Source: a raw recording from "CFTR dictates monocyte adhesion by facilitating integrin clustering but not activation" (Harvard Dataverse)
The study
The authors examine how CFTR, the chloride channel mutated in cystic fibrosis, affects monocyte adhesion and the integrins involved. The flow-chamber collection covers three experiment days, with or without the chemokine CCL2 and with 0, 10 or 50 µM CFTR inhibitor.

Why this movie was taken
It is one of several short 'Adherence' fields recorded on 2022-09-08 with CCL2 and no inhibitor, allowing comparison with the other conditions. 'Adherence' names the assay, not what each cell does. Monocytes (source not recorded for this assay; human blood monocytes elsewhere in the study) are in a chamber described in the paper as coated with P-selectin and ICAM-1. Transmitted light with DIC-like relief, no fluorescence; integrins are not labelled. The dark band at the top appears to be the channel wall. Flow runs right to left (inferred). 30 raw frames, 0.1 s apart, 0 to 2.9 s (rate inferred); 512 x 512 px, about 0.97 µm per pixel (inferred). Shear stress and time since flow began are unknown; no addition during the movie is recorded. Fixed contrast, no registration. Cell density differs between fields, so one field cannot establish a treatment effect.

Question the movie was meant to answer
With CCL2 and no CFTR inhibitor, how do the monocytes in this field behave under flow over about 3 s?

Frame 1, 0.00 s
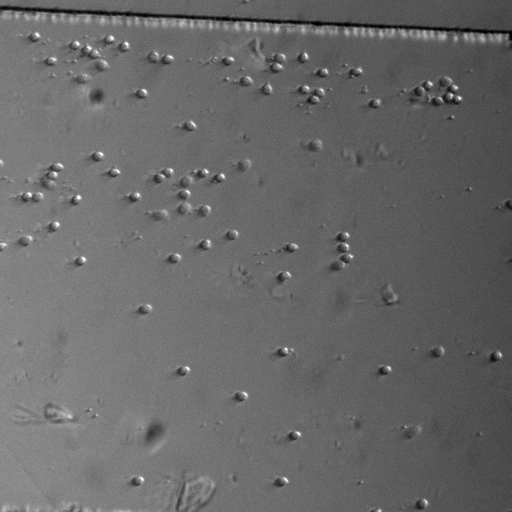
Monocytes are being tested on an artificial vessel wall, where they must hold on against flow. P-selectin on the floor normally binds PSGL-1 on the monocyte through fast, short-lived bonds that slow the cell and let it roll. CCL2, acting through CCR2, can then switch β2 integrins such as LFA-1 and Mac-1 to a high-affinity state that grips ICAM-1 and stops the cell. CFTR is uninhibited here, so this field gives one example of the chemokine-treated condition against which the inhibitor fields can be compared; integrin state itself is unlabelled and can only be inferred from how cells move.

Several dozen monocytes already lie at the floor, some single and others in small groups, the densest near the channel wall. Groups may form when a captured cell helps catch the next, though uneven delivery could do the same. Most cells are compact, round and about 12 µm across, with strong relief, so they have spread little. A few are broader and flatter-looking, perhaps early spreading or a slightly different focus. Small particles trail on the inferred downstream side of some cells; they could be membrane fragments, platelets or debris. One frame cannot separate rolling from firm arrest; displacement over the next 3 s will.

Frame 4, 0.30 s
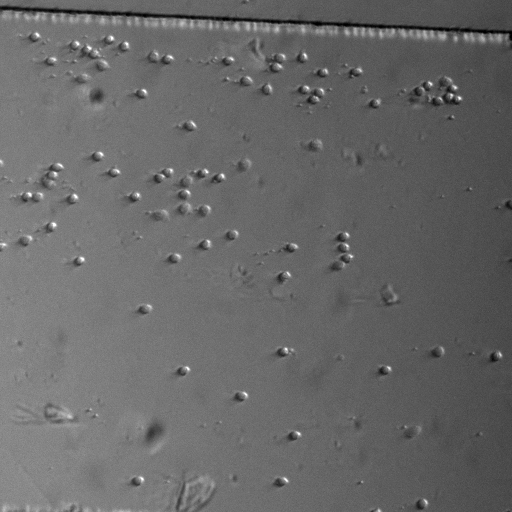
Two adhesive states now separate in this field: most monocytes hold still against flow, while a few creep along the floor. Near the downstream edge, three round single cells shift in the inferred flow direction, two by roughly 3 µm and one by 1.5 µm, or about 5 to 11 µm/s. Freely carried cells near the wall would normally travel far faster, so these are probably rolling: PSGL-1 bonds to P-selectin break at the rear as new ones form in front. Their unequal advances fit a small, fluctuating number of bonds, though actual rotation is not resolved.

Neighbours only a few cell diameters away stay put, so a local lack of flow is an unlikely explanation for their stillness. Chemokine-activated β2 integrins gripping ICAM-1 could hold them, but 0.3 s cannot exclude a pause on selectin tethers. The clustered cells keep their arrangement, and no new capture or clear detachment is seen.

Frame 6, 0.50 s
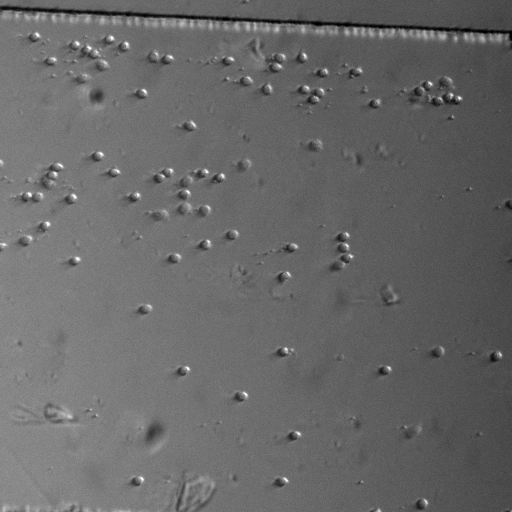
One monocyte loses its hold altogether and is swept away. This round cell in the upstream cluster near the channel wall had stayed within about 0.5 µm of its place; between 0.4 and 0.5 s it leaves, and its blurred trail runs about 170 µm downstream from the vacated spot within a single frame. So abrupt a loss suggests that few bonds held it and none re-formed in time. Its neighbours keep their places, so being in a group does not guarantee firm arrest.

The rolling monocytes slip but are caught again. One of the downstream trio moves about 6 µm in 0.2 s; it is smeared along the flow midway, then sharp again, so it probably slipped when a bond broke and the next one held. In neutrophils on P-selectin, breaking one load-bearing tether makes the cell jump forward in this way (PMC4928115). The second moves about 4 µm, mostly in the last 0.1 s, while the third advances only about 1 µm. Slowing could mean more tethers or the first β2-integrin grip, but selectin bonds alone can also cause such pauses.

Most other monocytes remain fixed, making integrin–ICAM-1 adhesion more plausible for them, though still unproven.

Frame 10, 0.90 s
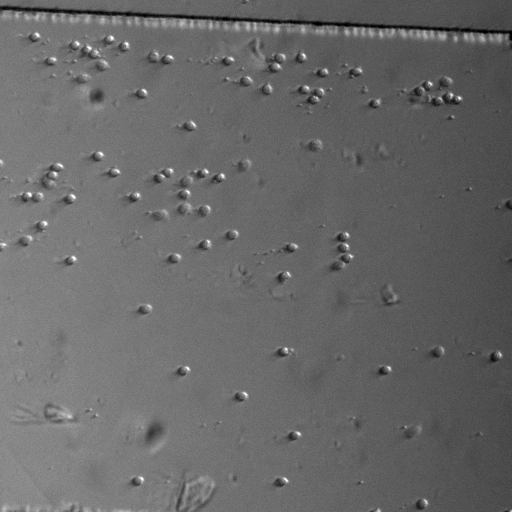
The mobile monocytes are now rolling more slowly, probably because more bonds share the pull of the flow. The downstream trio advances about 4, 3 and 1 µm in 0.4 s, roughly 10, 7 and 3 µm/s, whereas the fastest of them averaged about 30 µm/s over the preceding 0.2 s. The first of these slips most in the opening 0.1 s, then creeps; the other two progress by steps near the limit of what can be measured. None smears along the flow as before, so no large slip between tethers is seen.

The monocyte that broke loose leaves the field as a faint trail at 0.6 s, travelling at 2.5 mm/s or more. Rolling is hundreds of times slower, so the trio must still be held by the floor. Another faint trail, probably an unattached cell or particle, crosses at 0.6 to 0.7 s without being caught.

More PSGL-1–P-selectin bonds could explain the braking, as could CCL2-activated β2 integrins beginning to catch ICAM-1. Since all three are still moving, none has yet arrested firmly. Near the channel wall, a single monocyte also creeps by about 1 µm, as it has from the start at 2 to 3 µm/s, so it too may rest on reversible bonds.

Most other monocytes, including those left in the upstream cluster, hold position. Nearly a second of stillness makes a brief selectin pause less likely for them, though integrin engagement remains an inference.

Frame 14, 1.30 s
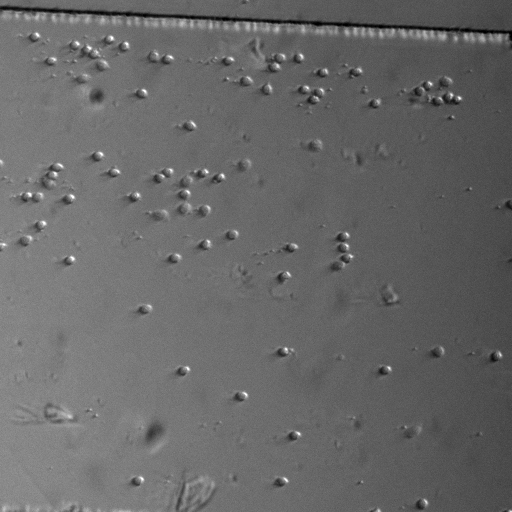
The rolling monocytes are close to stopping, while a slowly creeping cell speeds up. The downstream trio advances only about 1 to 1.5 µm each in 0.4 s, or roughly 2 to 4 µm/s, so the fastest has slowed further. More P-selectin bonds or the first β2-integrin grips on ICAM-1 could brake them; the continued creep, near the measurement limit, does not yet show firm arrest.

Near the channel wall, the single creeping monocyte moves 2 to 3 µm, about half of it in the last 0.1 s. Its pointed side becomes rounder, perhaps as a tether lets go or the cell body turns. A cell downstream of it also inches forward by about 1 µm, so cells that look settled at a glance may be resting on reversible bonds.

Faint trails of unattached cells or particles cross the field between 1.0 and 1.3 s, with no visible capture. One passes over the trio without a matching jump in their rolling. Most other monocytes keep their places, so firm adhesion remains plausible for them.

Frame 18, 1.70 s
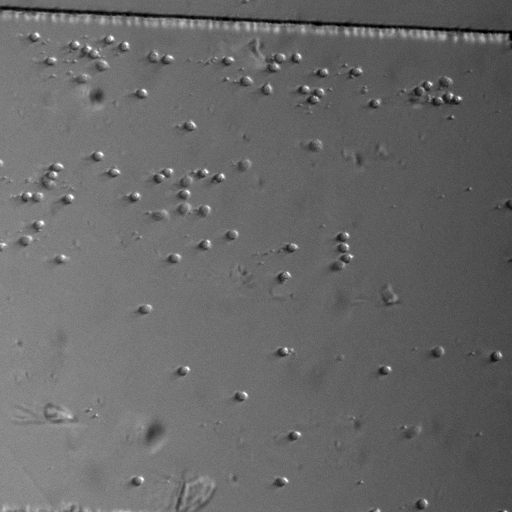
One of the monocytes that had nearly stopped breaks loose again, so its braking was not firm arrest. This downstream cell creeps at first, speeds up and covers about 5 µm in the last 0.1 s, roughly 8 to 9 µm in all. It is drawn out along the flow but can still be followed near the floor. An unattached cell passing beside the channel wall at 1.4 to 1.5 s travels about 2.3 mm/s, over forty times faster, so this is a slip on remaining tethers rather than a detachment. The pattern fits load sharing: as one PSGL-1–P-selectin bond fails, the remaining bonds carry more force and fail sooner. If β2 integrins had begun to grip ICAM-1, the grip was too weak or brief to hold.

Its two mobile companions advance only about 2 µm and less than 1 µm, so each cell's own bonds probably set much of its speed. A monocyte cut off by the field's edge, near the upstream corner, does slip by about 5 µm shortly before, between 1.4 and 1.6 s, so a change in flow felt most by weakly held cells cannot be excluded. The slipping cell near the channel wall creeps another 2 µm, more evenly than before.

Most other monocytes hold position without clear capture or loss, which keeps integrin-mediated arrest plausible for them.

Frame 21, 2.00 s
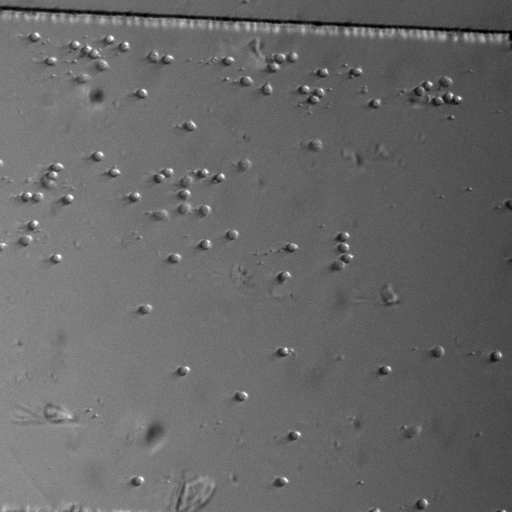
Braking and slipping trade places between the rolling monocytes, which fits each cell depending on its own few bonds. The downstream cell that appears to have just broken loose is caught again: it advances about 1.5 µm, then a little over 1 µm in each of the next two frames, and looks round again after being drawn out along the flow. New PSGL-1–P-selectin tethers probably share its load. A companion that had been creeping speeds up to 1.5 µm, then jumps about 3 µm in 0.1 s and slows to about 1 µm in the next. The third moves 1 µm or less. The jumps are staggered by about 0.2 s, so one brief flow pulse would not explain them. The spells of faster rolling do overlap, however, and a slower fluctuation in flow could still load several cells together.

Near the channel wall, the slipping monocyte moves about 4 µm and accelerates slightly, bringing it almost against its downstream neighbour. Whether that cell will stop it is still open; so far the neighbour has not moved.

Most others remain fixed, with no clear capture or loss. CCL2-activated β2 integrins could hold them, but that remains an inference.

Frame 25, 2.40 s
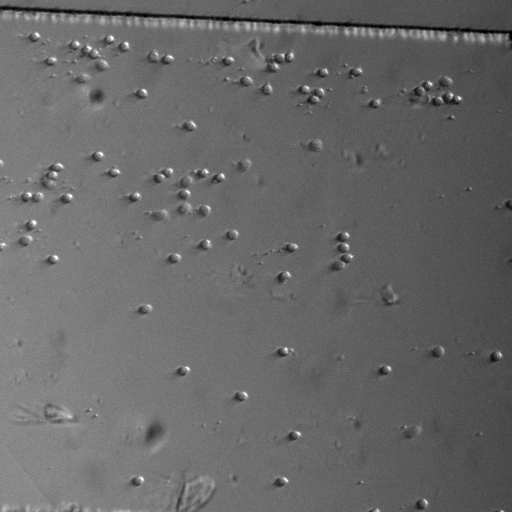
The rolling monocytes settle back into a slow creep with no large slips, so their tethers are again replaced about as fast as they fail. Of the downstream trio, one advances about 3 µm in 0.4 s, fastest in the middle of the interval and slowing toward the end, and a second about 2 µm in small, fairly even steps. The third moves 1 µm or less, within measurement error. It is the best candidate for arrest, but an earlier pause ended in a slip, so stillness this short cannot tell β2-integrin grip from several P-selectin bonds.

Near the channel wall, the slipping monocyte moves about 2 to 3 µm more, mostly early, and comes up against its downstream neighbour, which holds. Its narrower outline suggests it has turned or been compressed. Physical blocking or cell–cell contact probably slows it here, so slowing need not mean integrin activation.

An unattached cell streams by close to the channel wall at 2.3 to 2.4 s, at about 1.6 mm/s, and another faint trail crosses at 2.2 s; neither is caught in view. Meeting the adhesive surface's neighbourhood is therefore not enough for capture, although their heights above the floor are unknown. Most attached cells stay fixed, without clear loss.

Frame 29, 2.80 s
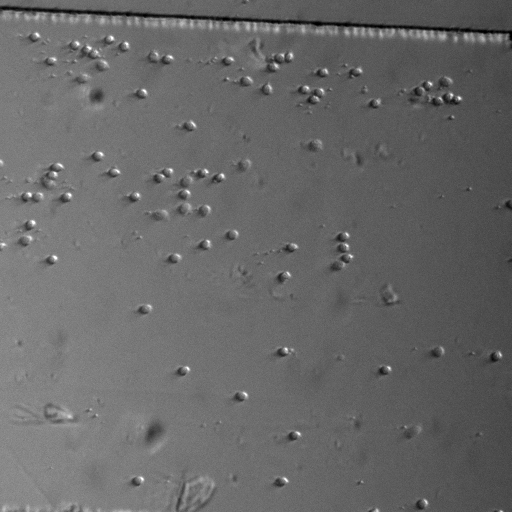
The mobile monocytes come nearly to rest, probably because their adhesive bonds now turn over more slowly. Of the downstream trio, two advance only about 1 µm in 0.4 s, roughly 2 to 3 µm/s and in small steps, and the third moves less than 1 µm. No cell jumps between tethers. More PSGL-1–P-selectin bonds, or early β2-integrin grips on ICAM-1, could explain this, but earlier pauses ended in slips, so it is not yet firm arrest.

Near the channel wall, the monocyte that met its neighbour has essentially stopped against it, and the neighbour does not yield. This supports contact or blocking as the brake, though new bonds to the floor may help.

The other monocytes stay put, with no clear capture or loss. Several unattached cells or particles still stream past as faint trails, at 2.5 to 2.8 s, so the attached cells are holding while flow continues. Nearly 3 s of stillness makes integrin-mediated arrest a good explanation for most of them, but in this unlabelled field it remains an inference, and many still look round rather than well spread.

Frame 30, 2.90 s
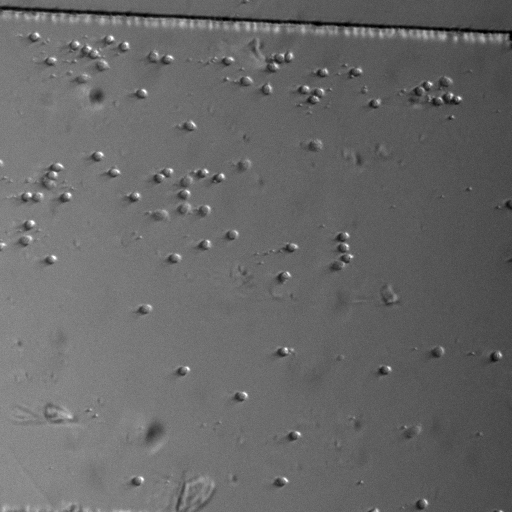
Two of the three downstream monocytes are still creeping, so their near-rest was not firm arrest. Each advances by about 1 µm or less in the flow direction, close to the measurement limit, while nearby cells hold position. The third shows no clear movement, but 0.1 s is too short to call it stopped. Turnover of P-selectin–PSGL-1 bonds probably still sets their pace, though weak integrin grips could add drag.

The monocyte near the channel wall stays against its neighbour, and no capture or loss is seen. Over 2.9 s, most cells in this field held against flow, a few rolled in fits and starts, and one detached and was carried off. Integrin-mediated arrest is plausible for the majority, but this field alone cannot establish it or show what CCL2 or CFTR contributed.

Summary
On this floor, P-selectin can slow monocytes through short-lived PSGL-1 bonds, and CCL2 can activate β2 integrins to grip ICAM-1 and stop them. Roughly nine in ten cells kept their places from 0 to 2.9 s. Three near the downstream edge travelled about 29, 24 and 10 µm. Their spells of creep and sudden slips are probably rolling on few bonds. One slipped fast at 0.3–0.5 s; another nearly stopped by 1.3 s, then broke loose by 1.7 s. Two still crept at 2.9 s. Two cells cut off by the field's edge also crept, one by more than 10 µm with a slip at 1.4–1.6 s, the other by about 3 µm.

One monocyte detached from an upstream cluster between 0.4 and 0.5 s and was swept out of view at 2.5 mm/s or more. Near the channel wall, another crept from the start, advanced about 14 µm, met a stationary neighbour by about 2.4 s and stayed there. The cell just beside that neighbour slid about 3 µm, mostly between 0.5 and 1.7 s. Several unattached cells or particles streamed past as faint trails, two of them near the channel wall at about 2.3 and 1.6 mm/s (1.3–1.5 and 2.3–2.6 s). No new capture was seen.

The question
The movie answers it partly. In this field most monocytes held position against flow for 2.9 s (compare 0.00 and 2.90 s). Three crept intermittently, averaging roughly 3–10 µm/s (0.00, 0.50, 1.70, 2.40 and 2.90 s), two near the wall shifted, two at the field's edge crept, and one detached (0.40 to 0.60 s). Free trails hundreds of times faster than the rollers show that flow continued, at least outside the immediate floor layer.

It shows movement clearly but not mechanism: integrins are unlabelled, and three seconds cannot separate firm arrest from a long pause on selectin. When the holding cells attached is also unknown. About 7% of cells shifted or left here, against 10–11% in two other CCL2 fields, about 40% in two fields without CCL2, and about 5% in one with CCL2 and 50 µM inhibitor, all of that day. This fits CCL2 strengthening the hold of attached cells and shows no obvious loosening by the inhibitor. With few fields and unmatched shear, time and density, it cannot establish either effect, and it says nothing about how many cells were captured in the first place.

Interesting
1. One roller nearly stopped by 1.3 s, crept, then slipped by 1.7 s. Load shifting onto fewer remaining bonds could explain this; in neutrophils, breaking one tether makes the cell jump (PMC4928115). Fast spells in several cells loosely overlapped, near 0.3–0.6 and 1.4–2.1 s, so a slow flow fluctuation may also contribute. The motion is clear, the cause moderately likely. Faster imaging with flow-tracking beads and PSGL-1- or β2-blocking antibodies would separate these.

2. Contact may both stabilise and fail to stabilise monocytes: one stopped against a neighbour at about 2.4 s, whereas a cluster member that had barely moved was lost within 0.1 s at 0.4–0.5 s. The lost cell may have been held by other cells more than by the floor. This is a low-confidence idea from single events. Contact-interface imaging, sparse seeding and L-selectin or PSGL-1 blockade could test it.

3. Small particles trail downstream of several stationary monocytes, in one case for about 30 µm, and mostly stay put; one string shifted a few µm downstream after about 2.2 s while its cell held. Platelets, shed membrane or beaded membrane strands are possible; debris caught in the cell's wake is too. Their presence is clear, their identity unknown. Membrane dye with CD41 and PSGL-1 labelling, imaged from first capture, would distinguish these.

